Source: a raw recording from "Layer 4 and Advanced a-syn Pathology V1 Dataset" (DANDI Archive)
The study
Alpha-synuclein preformed fibrils (PFFs), which seed Lewy-like aggregates, were injected into mouse primary visual cortex (V1), and neuronal calcium was imaged there in vivo months later. The file does not say whether this mouse got fibrils or was a control.

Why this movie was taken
It is one of many runs collected to follow V1 activity; this one belongs to the Thy1-jRGECO1a group aged for an advanced stage. It is a spontaneous activity run in live mouse 1127, 11 months after injection. Two-photon imaging of jRGECO1a, a red calcium indicator in excitatory neurons, brighter when they fire; it does not label aggregates. Left: fluorescence. Right: same field, rise above each pixel's 30th percentile in this clip (dF/F, black 0%, white +54%); fine speckle is noise, embossed edges are tissue motion. 150 frames, 0 to 59.6 s, 0.4 s apart; each averages 4 raw frames (10 Hz), so fast events are blurred. Excerpt: raw frames 110-709 of 3000. Frames were rigidly aligned (largest shift 2 px) and smoothed in time and space; bleaching not corrected. Scale not recorded; view may be rotated or mirrored; contrast is set for this movie alone.

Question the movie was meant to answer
What spontaneous calcium activity, if any, do neurons in this V1 field show over about a minute, where, when, and is any of it shared between cells?

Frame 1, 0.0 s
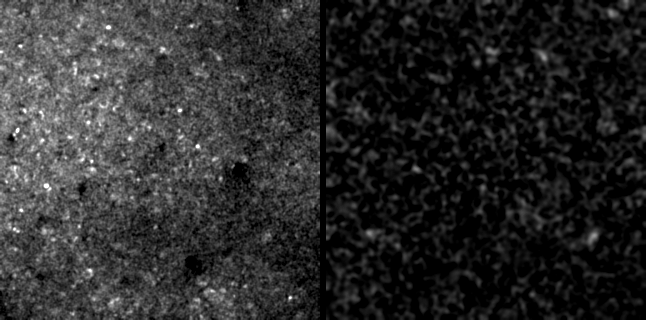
These are excitatory neurons of mouse V1, embedded in a dense mesh of their own dendrites and axons, and jRGECO1a reports their firing. Each spike opens voltage-gated calcium channels; calcium binds the indicator, fluorescence jumps, then decays over roughly a second as pumps clear the ion. Without a set visual stimulus, cortical neurons still fire through recurrent and thalamic input, in other V1 recordings often sparsely and partly together with changes in arousal. The run asks what remains of that activity 11 months after injection; fibril-seeded aggregates could disturb it, but this animal's treatment is unknown and aggregates are unlabelled.

At this moment the network looks quiet. Diffuse neuropil fills the field, with few clearly outlined cell bodies. The dark, rounded gaps are probably vessels crossing the plane or unlabelled somata. The small bright puncta are steady in brightness at best guess, since they do not stand out in dF/F: they may be dendrites cut across, indicator trapped in lysosomes (known for jRGECO1a), or lipofuscin in an old brain. Only a few compact spots rise weakly above the speckle, two of them in the close-up; these could be small calcium signals in single cells or processes, but one frame cannot separate them from noise. No field-wide rise suggests shared firing.

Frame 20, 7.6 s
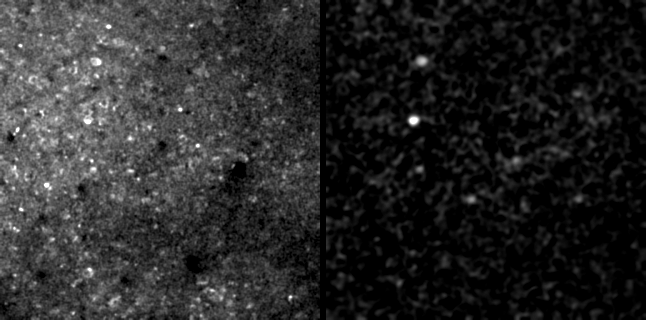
Single neurons are now firing against a fairly quiet network. Around 4.0 s one cell in the lower indicator-rich area flashes strongly, peaks near 4.4 s and is almost back to baseline by 5.2 s, as expected from a short spike burst followed by calcium clearance. The same site was faintly raised at 0.0 and 2.4 s, so that earlier weak spot was probably real activity. A far-side soma also lights at 4.4 s, and the neuropil lifts by about 4% at 2.0 and 4.4 s across the whole field while the steady puncta keep their contrast. This could be weak shared synaptic input. Another weak site, in the dim region, recurs from 2.4 s and is clearest at 4.8 to 5.2 s.

By 7.6 s two different neurons, both near baseline at 6.4 s, light up as rounded, soma-like profiles, with fainter spots elsewhere. They may share an input, but one overlap could be chance, and neither the 4.0 s cell nor the neuropil joins in, which argues against a field-wide event. The stronger one sits on a previously bright punctum, so at least that punctum coincides with a responsive cell and is not simply inert lipofuscin.

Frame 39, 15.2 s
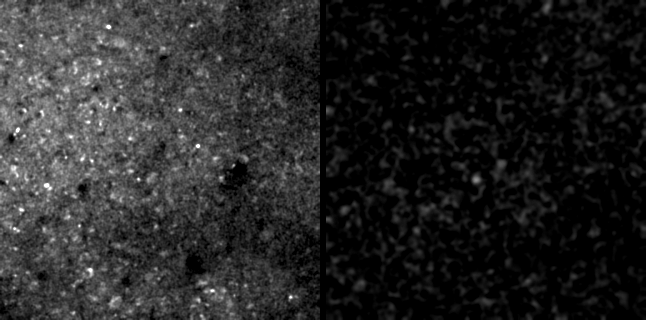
Firing keeps passing from one neuron to another, with brief, changing overlaps. Both cells active at 7.6 s are back near baseline by 8.8 s, so their calcium is cleared within about a second, as expected after a brief burst. The stronger one fires again, more weakly, at 12.8 s, which confirms it as a live, repeatedly active neuron.

The weak spot below that pair at 7.6 s returns more clearly at 9.6 to 10.0 s, so it was probably real activity. The dim-region site across the field rises near 9.2, 11.2 and 14.0 s with quieter spells between, so it is a repeatedly active cell or process.

Near 12.4 s one neuron in the lower mid-field fires strongly and two weaker sites rise with it, still visible at 12.8 s, while the neuropil stays flat; this overlap may be chance. At 14.0 to 14.4 s the pattern differs. A new neuron beside a small dark gap jumps by about 50%, the dim-region cell and a margin cell rise in step, the cell of 4.0 s brightens weakly, and the neuropil lifts by about 2%. That grouping suits weakly shared drive better. All have faded by 15.2 s, when only one weak spot stands out.

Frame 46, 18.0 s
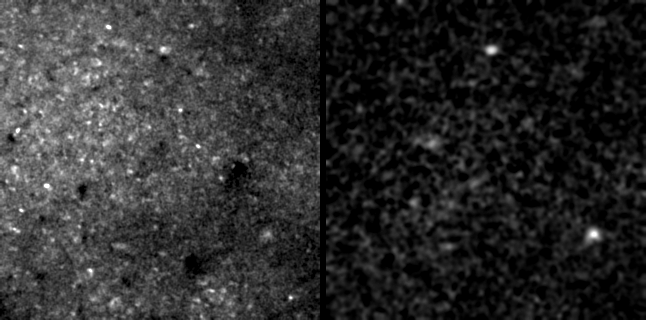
Two neurons far apart in the field now fire strongly within the same second, the clearest overlap since 7.6 s. The one in the dimmer, indicator-poor region fires first, at 16.0 s, fades almost to baseline by 17.2 s, then climbs again to a stronger peak at 18.0 s. This looks like two bursts, with calcium largely cleared between them. Its soma-sized profile also brightens in raw fluorescence.

The second neuron, against a small dark gap, is faint at 17.2 s, jumps by 17.6 s and stays high at 18.0 s. A weaker, diffuse site in the indicator-rich area rises alongside it.

A common input or arousal change could recruit these cells, but the first burst at 16.0 s had no strong partner, and most of the field stays quiet. The background is only slightly higher at 18.0 s. Several steady puncta also dim, so a small focus shift may contribute, though it would not easily explain the first cell's separate rises.

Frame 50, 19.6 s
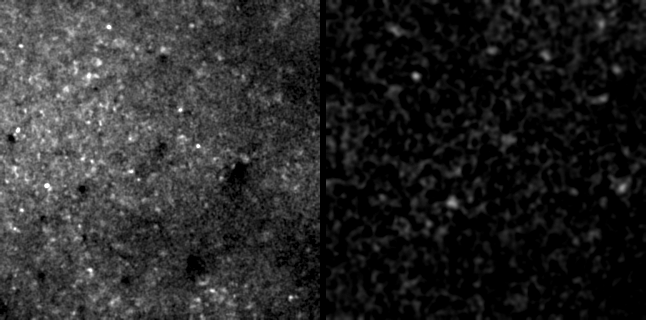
Firing passes from the dim-region neuron to several others in a loose cluster. That cell holds its peak to 18.4 s, weakens at 18.8 s and is nearly at baseline by 19.2 s, a graded fall that fits calcium being pumped out after a burst. As it fades, a neuron in lower mid-field rises at 18.4 s and peaks at 18.8 s. Another, on the far side, is strong at 18.8 and 19.2 s with a weaker neighbour, and a compact site in the indicator-rich area stays lit from 18.8 to 19.6 s.

These staggered, overlapping onsets could reflect a brief shared drive. The neuropil also lifts by about 4% at 18.4 s and sinks by 19.6 s, which might be weak synaptic input. The steady puncta lose about a tenth of their contrast over the same frames, however, so a focus shift may contribute. Most of the field still does not join in.

The neuron beside the small dark gap falls from about 50% at 18.0 s to 22% at 18.4 s and baseline by 18.8 s, then begins to rise again at 19.6 s. The change fills a soma-sized profile while the gap and the neighbouring puncta hold steady, so this is probably a second repeatedly bursting neuron clearing its calcium, and its 18.0 s overlap with the dim-region cell was real.

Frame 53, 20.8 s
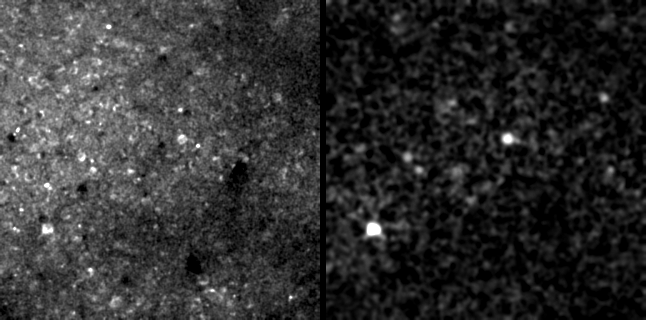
One neuron now fires harder than any cell seen so far, and a second joins it as the 18-19 s group fades. The first, next to a small dark gap in the lower indicator-rich area, is the same cell that flashed at 4.0 s. It is only slightly raised at 20.0 s, clearly up at 20.4 s and off the top of the dF/F scale at 20.8 s. A rise sustained over several frames suggests a train of spikes adding calcium faster than pumps remove it. Its soma also brightens in raw fluorescence.

The second neuron, in mid-field, shows only a weak smear until 20.4 s, then jumps at 20.8 s with a ring-like profile, as expected when indicator fills cytoplasm but not nucleus. Two small neighbouring sites rise more weakly.

The neuron beside the upper small dark gap fires a shorter burst just before, peaking at 20.0 s and clearing as these two rise. The neuropil lifts by nearly 4% at 20.8 s with the steady puncta at their usual contrast, so this lift is probably neuropil calcium from weak shared input instead of a focus shift. The staggered onsets fit a loose common drive acting on only a few cells.

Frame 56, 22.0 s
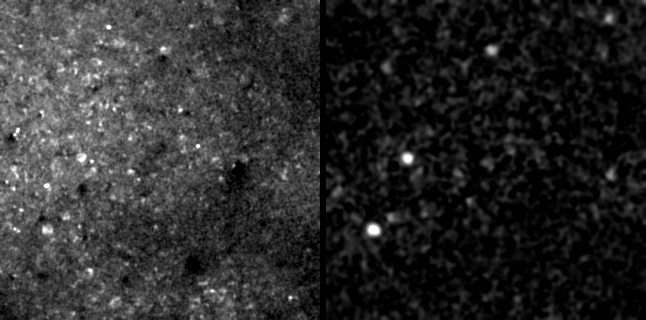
Firing is now prolonged in one neuron and spreads to a second, while the mid-field cell drops out. The strong neuron in the lower indicator-rich area stays off scale through 21.6 s and has lost about a quarter of its signal by 22.0 s. Since earlier single bursts cleared in about a second, this probably reflects continued spiking. Near it, one of the two weak sites at 20.8 s proves to be a neuron: it jumps by 21.2 s and stays bright to 22.0 s, so these two cells overlap for about a second, while the site beside it fades.

The mid-field neuron peaks at 21.2 s, has lost about a quarter of its rise by 21.6 s and most of it by 22.0 s. A short tail on it may be a dendrite. Its loss fits calcium clearance. The neuron beside the upper small dark gap, quiet at 20.8 s, fires again at 21.6 to 22.0 s, so it is replacing the mid-field cell instead of marking movement.

Steady puncta dim by about 8% at 21.6 s, so a small focus shift may exaggerate some of these differences. It would not explain opposite changes in separate somata, and sharing stays limited to a few cells.

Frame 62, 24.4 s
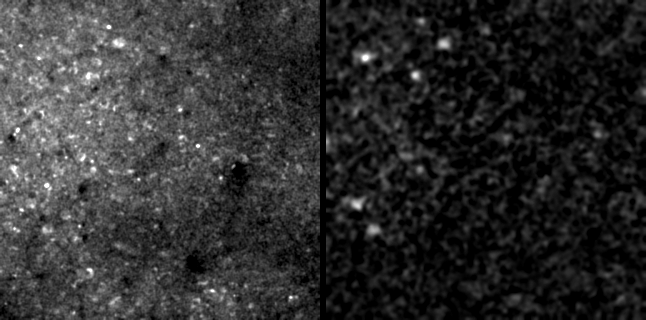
Firing shifts from the two long-active neurons to a new, loosely grouped set in the indicator-rich area. Both neurons drop sharply by 22.4 s, as the neuropil also sinks to baseline. Calcium clearance probably explains most of this, since jRGECO1a has a half-decay near 0.4 s in V1 (PMC4846379). They then diverge: one is lost by 22.8 s, while the other climbs again from 23.2 s, stays strong to 24.0 s and weakens by 24.4 s. That independent rise probably marks a second burst.

As it fades, several cells come up in sequence. One near the field's edge and another nearby start faintly at 23.6 to 24.0 s and strengthen, a third jumps at 24.4 s, and a site beside the fading neuron builds over the same second. The neuropil climbs with them, by about 3.5% in every part of the field at 24.4 s, while the steady puncta keep their usual contrast. Staggered onsets riding on such a lift fit weakly shared synaptic drive better than movement. The neuron beside the upper small dark gap, active at 21.6 to 22.0 s, stays silent, and most cells do not join.

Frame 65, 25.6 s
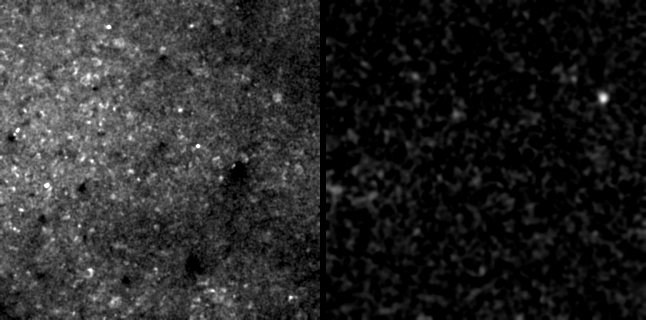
The loosely grouped set finishes firing cell by cell, and activity passes to a single neuron across the field. At 24.8 s the cell near the indicator-rich edge has weakened markedly, while two others in the group reach their peaks. These then fade through 25.2 s, leaving only a faint trace of one by 25.6 s. Calcium clearance after staggered bursts fits this better than a common switch-off. These cells overlapped for about a second but peaked separately, so any shared drive was loose.

The new neuron, toward the far margin, is weak at 25.2 s and strong at 25.6 s, and its rounded soma brightens in raw fluorescence. The same site was raised more weakly at 20.4 to 20.8 s, when the neuropil was rising. It now fires as the neuropil falls back to baseline, so its activity does not simply follow the background. A real spike burst without wider recruitment is likely. The neuron beside the upper small dark gap shows no comparable burst here, so the two are not firing together.

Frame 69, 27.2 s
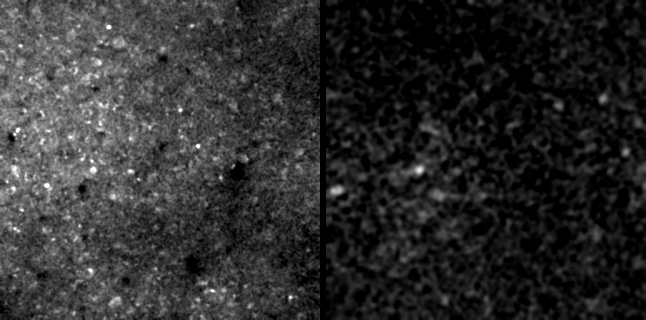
Firing returns to the indicator-rich area as the lone far-side neuron falls silent. That neuron stays strong to 26.0 s, drops by 26.4 s and leaves only a faint spot by 27.2 s, as expected when spiking stops and calcium is cleared. A second, weaker far-side site lingers from 26.4 s, possibly a small cell or process.

A neuron at the indicator-rich edge, faint until 26.4 s, jumps at 26.8 s and holds. At 27.2 s another joins it abruptly in the central indicator-rich area, with a bright profile in raw fluorescence. This is the small site that rose at 7.2, 9.6 and 20.8 s, so it is a repeatedly active neuron. The neuron that fired so hard at 20.8 s lies elsewhere and stays near baseline. A third site nearby rises weakly.

The neuropil also lifts from 26.8 s, most strongly, by about 5%, around these cells and by only about 2% or less in the upper field. The steady puncta keep their contrast, so the lift is probably local synaptic or dendritic calcium accompanying this small group, although some out-of-focus somatic signal could add to it.

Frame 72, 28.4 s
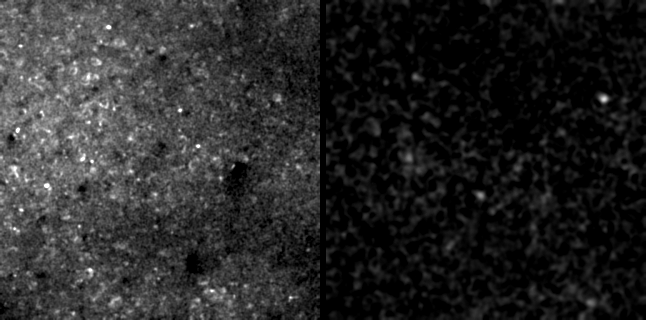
The indicator-rich group falls quiet while one neuron toward the far margin becomes active. The edge neuron drops to near baseline by 27.6 s. The central neuron that joined at 27.2 s fades more gradually and leaves only a smear by 28.0 s, as its bright profile is lost from raw fluorescence. A third neighbour holds to 27.6 s, then weakens. These separate declines fit calcium clearance after staggered bursts. One small site nearby comes up at 27.6 s and persists to 28.4 s, so it may be a cell or process firing independently.

The far-margin neuron, only weakly raised until 27.6 s, jumps at 28.0 s and stays bright at 28.4 s, with its rounded soma visible in raw fluorescence. It occupies the same place as the cell of 25.6 s, so this is a second burst about two seconds after the first. The neuropil again sinks at that step, and the steady puncta sharpen by about 4%, so a slight focus change may help this soma stand out. Its earlier rise at 20.4 to 20.8 s came with climbing neuropil, so focus alone is an unlikely cause and repeated firing is the better reading.

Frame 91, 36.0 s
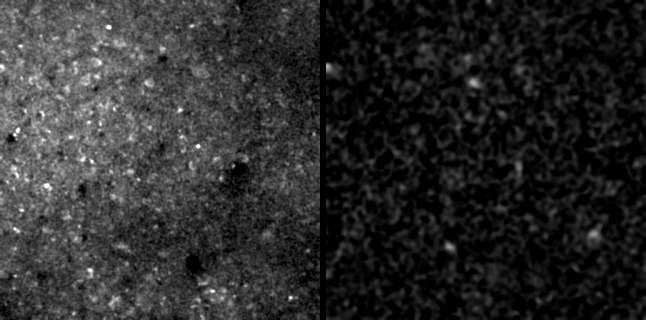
The network settles into a lull broken by single-cell firing, then a scattered set of neurons becomes active. The far-margin neuron is silent by 29.6 s. Near 30.8 s the strong neuron of the lower indicator-rich area fires again, about 60% above its baseline with its soma bright in raw fluorescence, and by 32.0 s it is almost back down, consistent with a brief burst and calcium clearance. The neuron beside the upper small dark gap bursts with it at 31.2 s, as the neuropil lifts by almost 3% with the steady puncta unchanged. This small overlap may reflect shared input.

The far-margin neuron returns strongly at 32.8 to 33.2 s, while the neuropil is flat, fades by 34.0 s and rises weakly again at 34.8 s, so repeated firing of this cell is well supported.

At 34.8 s two other neurons flare, with a weaker site nearby. By 36.0 s different cells have replaced them, including a rounded soma in mid-field and the dim-region neuron, both visible in raw fluorescence. This could be loosely shared drive, but the partners change and most cells stay quiet. Some puncta dim slightly as neuropil rises at 36.0 s, so movement may inflate the weakest signals.

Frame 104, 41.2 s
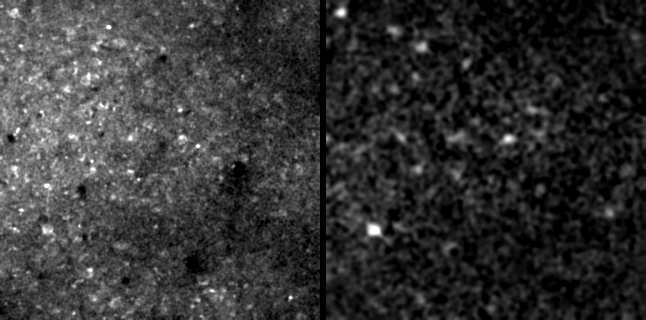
The network falls into one of its quietest spells, then several neurons become active together. First, single cells fire in turn: the 36.0 s set mostly fades by 36.8 s, the central indicator-rich neuron of 27.2 s peaks near 37.2 s, and a neuron toward the field's margin rises at 37.6 s and peaks at 38.0 s. Both have cleared by 39.6 s, when neuropil is at its lowest and almost nothing rises above noise. The neuron beside the upper small dark gap is the main exception, with short bursts at 38.8 and 40.4 s that fade before the next event.

By 41.2 s the strong lower indicator-rich neuron has gone from near baseline to the top of the dF/F scale, its soma newly bright in raw fluorescence, so a strong spike burst is likely. Distant cells flare with it, weaker sites join, and the neuropil lifts by about 5% in every part of the field. The steady puncta and the tissue position do not change at this step, so a focus shift is a poor explanation. This is the best candidate yet for shared drive, perhaps recurrent input or arousal.

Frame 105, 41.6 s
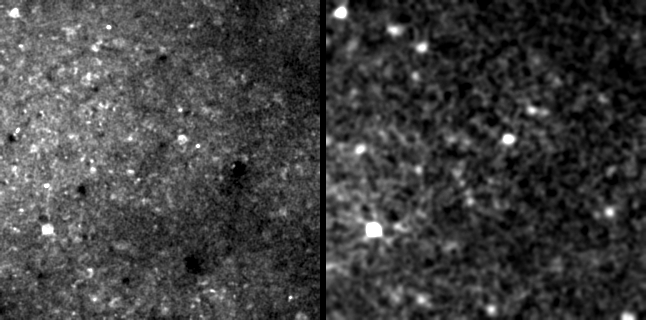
The network's most widely shared firing so far strengthens, with neurons across the field gaining calcium together instead of replacing one another. The strongest neuron, in the lower indicator-rich area, goes further off the top of the dF/F scale and its soma now stands out in raw fluorescence, so spikes are probably adding calcium faster than pumps remove it. Several distant cells active at 41.2 s also brighten, including a mid-field soma with a ring-like profile. New sites join: one in the indicator-rich area and others along the field's margin.

This joint rise makes brief shared drive, perhaps recurrent input or arousal, much more likely than chance. Nearly a third of the sites that fire at other times are up at this moment, against a usual tenth. The neuropil also climbs everywhere, by 7 to 15%, most around the strongest neuron. In V1, neuropil signal sums axons, dendrites and synapses of many cells (PMC5519560), so this is probably shared synaptic and dendritic calcium. Steady puncta keep their contrast and the tissue does not shift, so a focus change would not explain it. Many individual somata still show no clear burst.

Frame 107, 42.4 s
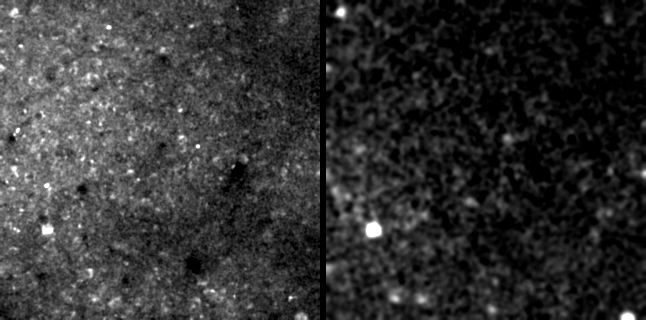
The shared episode reaches its widest extent and then breaks up, leaving a few neurons still loaded with calcium. At 42.0 s the cells in the upper indicator-rich area have already weakened and the far-side cell has dimmed, but the mid-field soma holds, lower-margin cells strengthen and further sites along the margins join. By 42.4 s the upper group is at or near baseline and the mid-field soma has fallen to about half its peak rise. The staggered start and finish fit brief bursts ending separately, followed by calcium clearance.

The strongest neuron stays off scale, so it probably keeps spiking after many partners stop. Two cells near opposite corners also persist, as do two weaker sites at the lower margin. Any common drive was therefore short, with cells differing in when they joined and how long they fired.

Neuropil holds near 10% through 42.0 s, then halves by 42.4 s, together with the somatic decline. Steady puncta change little and the tissue stays in place, so this looks like shared synaptic and dendritic calcium draining as the event ends, at a speed the indicator can follow.

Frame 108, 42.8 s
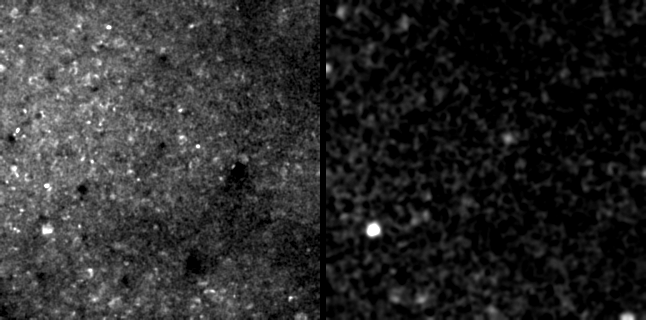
The shared episode is now almost over, and the strongest neuron outlasts nearly all its partners. It stays off the top of the dF/F scale although its bright area shrinks a little and its soma dims slightly in raw fluorescence. Calcium is probably starting to clear faster than new spikes add it, but saturation hides the true size of the fall.

The two corner cells, which persisted together at 42.4 s, now separate: one drops to a faint trace while the other weakens only modestly. Both lower-margin sites fade too. The mid-field soma's faint residue hardly changes, and a small site at the indicator-rich edge stays lit. These unequal declines suggest that each cell's own spiking and clearance set the duration, whatever triggered the start.

Neuropil sinks further, from about 5% to 2%, while the steady puncta keep their contrast. No ongoing common input is evident, and the fall probably reflects real decay of network calcium.

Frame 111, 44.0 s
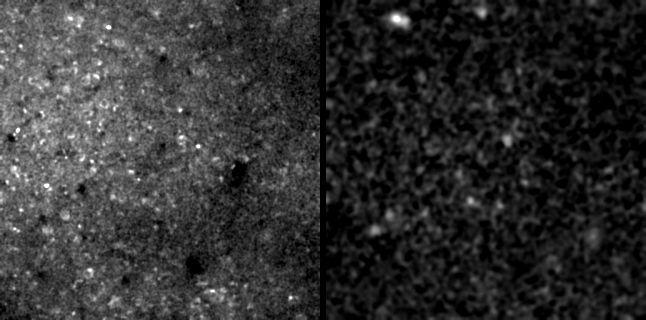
The strongest neuron finally stops firing hard as activity restarts elsewhere. Its soma signal shrinks by 43.2 s, is weak at 43.6 s and faint at 44.0 s. This stepwise decline over about a second fits calcium clearance once spiking has largely ended. The remaining corner cell is already near baseline by 43.2 s.

The mid-field soma, which had only a residue, jumps at 43.2 s, holds to 43.6 s and mostly clears by 44.0 s. This is probably a second burst, so the shared episode did not silence it for long. A cell in the upper indicator-rich area rises with it, then a close neighbour joins at 43.6 s and dominates at 44.0 s. These may be two adjacent neurons firing in turn, or a soma and its process.

The mid-field and upper cells could share input, but their overlap is brief and the neuropil stays low at 43.2 s. Its lift to about 4% at 44.0 s, with a few weak new sites and no change in the steady puncta, comes too late to explain these onsets. It may be a fresh, weak wave of input.

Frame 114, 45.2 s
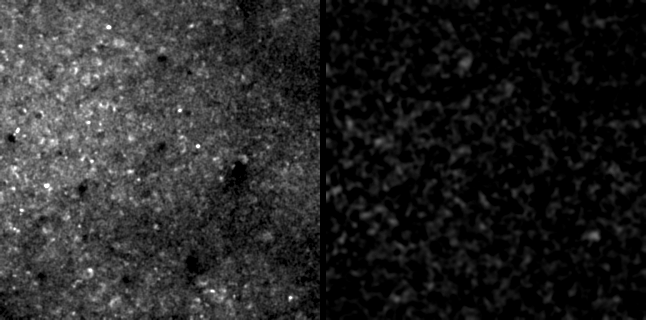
The network slides back into a lull, with activity passing briefly to the dim-region neuron before most cells fall silent. The adjacent pair in the upper indicator-rich area weakens by 44.4 s and is at baseline by 44.8 s, as expected when spiking stops and calcium is cleared.

The dim-region soma, only a diffuse haze at 44.0 s, brightens sharply by 44.4 s, holds to 44.8 s and is weak by 45.2 s. By position it is the cell that fired at 16.0 and 18.0 s, not the far-margin neuron of 25.6, 28.0 and 32.8 s, so the poorly labelled part of the field holds at least two repeatedly active neurons. It rises with a neuropil lift of about 4% and fades as that lift ends, as it did at 18.4 s, which could reflect weak input reaching it.

A cell in the indicator-rich area appears at 44.4 s as a lopsided ring, possibly cytoplasmic calcium around an unlabelled nucleus. Only one edge remains at 44.8 s, so tissue movement could contribute. By 45.2 s the neuropil is low and the steady puncta are sharp, so the quiet is probably a real drop in activity, with no shared drive evident.

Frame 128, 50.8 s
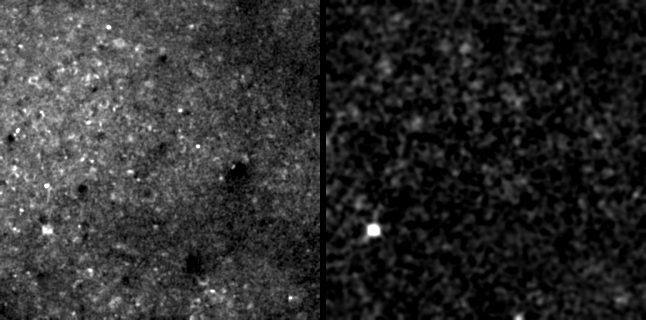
The network stays in its longest lull so far, then one neuron fires hard almost alone. From 46.0 to 50.0 s mostly faint, brief sites appear. The exception is a cell near the indicator-rich margin that fires at 46.8 s and fades by 47.6 s. A compact spot in the upper dim region follows at 48.0 s, and a small ring shows in the indicator-rich area at 48.8 s, possibly cytoplasmic calcium around an unlabelled nucleus. At 47.2 s the neuropil lifts by about 3% with little somatic firing, while the steady puncta hold. Such lifts therefore need not recruit many visible somata; weak or subthreshold-level synaptic input is a possible cause.

By 50.8 s the strong neuron of the lower indicator-rich area has gone from near baseline at 50.0 s to off the top of the dF/F scale, about 90% up. Its compact soma is newly bright in raw fluorescence while nearby puncta hold steady, so a strong spike burst is much likelier than movement. It sits exactly where the 20.8 and 41.6 s cell did. A cell at the lower margin, already up at 50.0 s, overlaps with it, but their onsets differ. Neuropil has risen by about 3%, yet no wider group joins by this moment.

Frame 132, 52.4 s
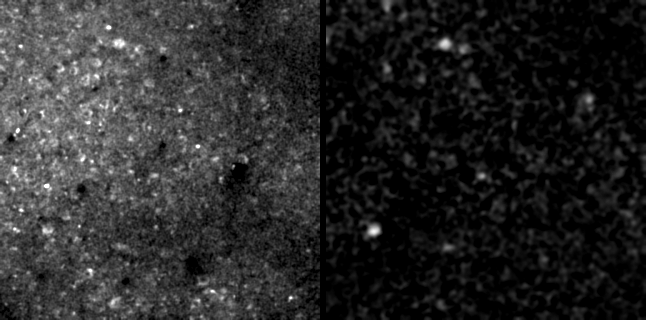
A small neighbouring group now fires while the strong neuron in the lower indicator-rich area sustains its burst. That neuron stays off scale through 52.0 s and is clearly weaker by 52.4 s, in dF/F and raw fluorescence. It has probably kept spiking before clearance took over.

In the upper indicator-rich area, three close sites rise together by 51.2 s but last differently. The smallest is strongest at once and nearly gone by 52.4 s; its neighbour peaks at 51.6 s and is weak by 52.4 s; the third builds to 52.0 s and remains bright. The two stronger ones brighten as somata in raw fluorescence, so they are probably separate neurons recruited by a local shared input; the smallest could be a process. Two weaker sites elsewhere also rise at 51.2 to 51.6 s.

The lower-margin cell fades by 52.0 s, and a soft far-side site rises at 52.4 s. Neuropil crests at about 3% across the field at 51.2 s, as the trio starts, and is back to baseline by 52.4 s while the long-lasting cell is still raised. The steady puncta barely change, so this looks like a weak, widespread input that drives only a few cells to fire.

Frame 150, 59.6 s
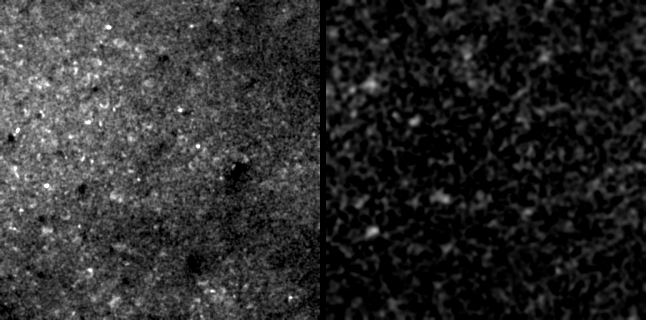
The network ends as it spent most of the minute, with single neurons or small sets firing in turn. The long-active cell in the lower indicator-rich area falls to a low at 52.8 s, then goes off scale again at 53.6 s, so this is probably a second burst after partial clearance. It is near baseline by 54.8 s, then returns strongly, off scale at 58.8 to 59.2 s and fading by 59.6 s. The dim-region soma overlaps with it at 53.6 s and peaks at 54.0 s. A compact site beside a small dark gap lights at 54.8 s, where movement is possible because the steady puncta dim.

At 56.0 s two separate sites rise together, the lower one a ring-shaped soma in raw fluorescence. An upper neuron fires strongly from 56.4 to 57.6 s and is silent by 58.4 s. Several weak sites coincide at 59.6 s, but speckle is also stronger throughout that last frame, so shared firing there is uncertain.

Over the minute, sparse, repeated bursts dominate, often on small neuropil lifts; the clearest sharing was the brief event near 41-42 s. Without treatment or a comparison animal, this cannot be attributed to fibrils.

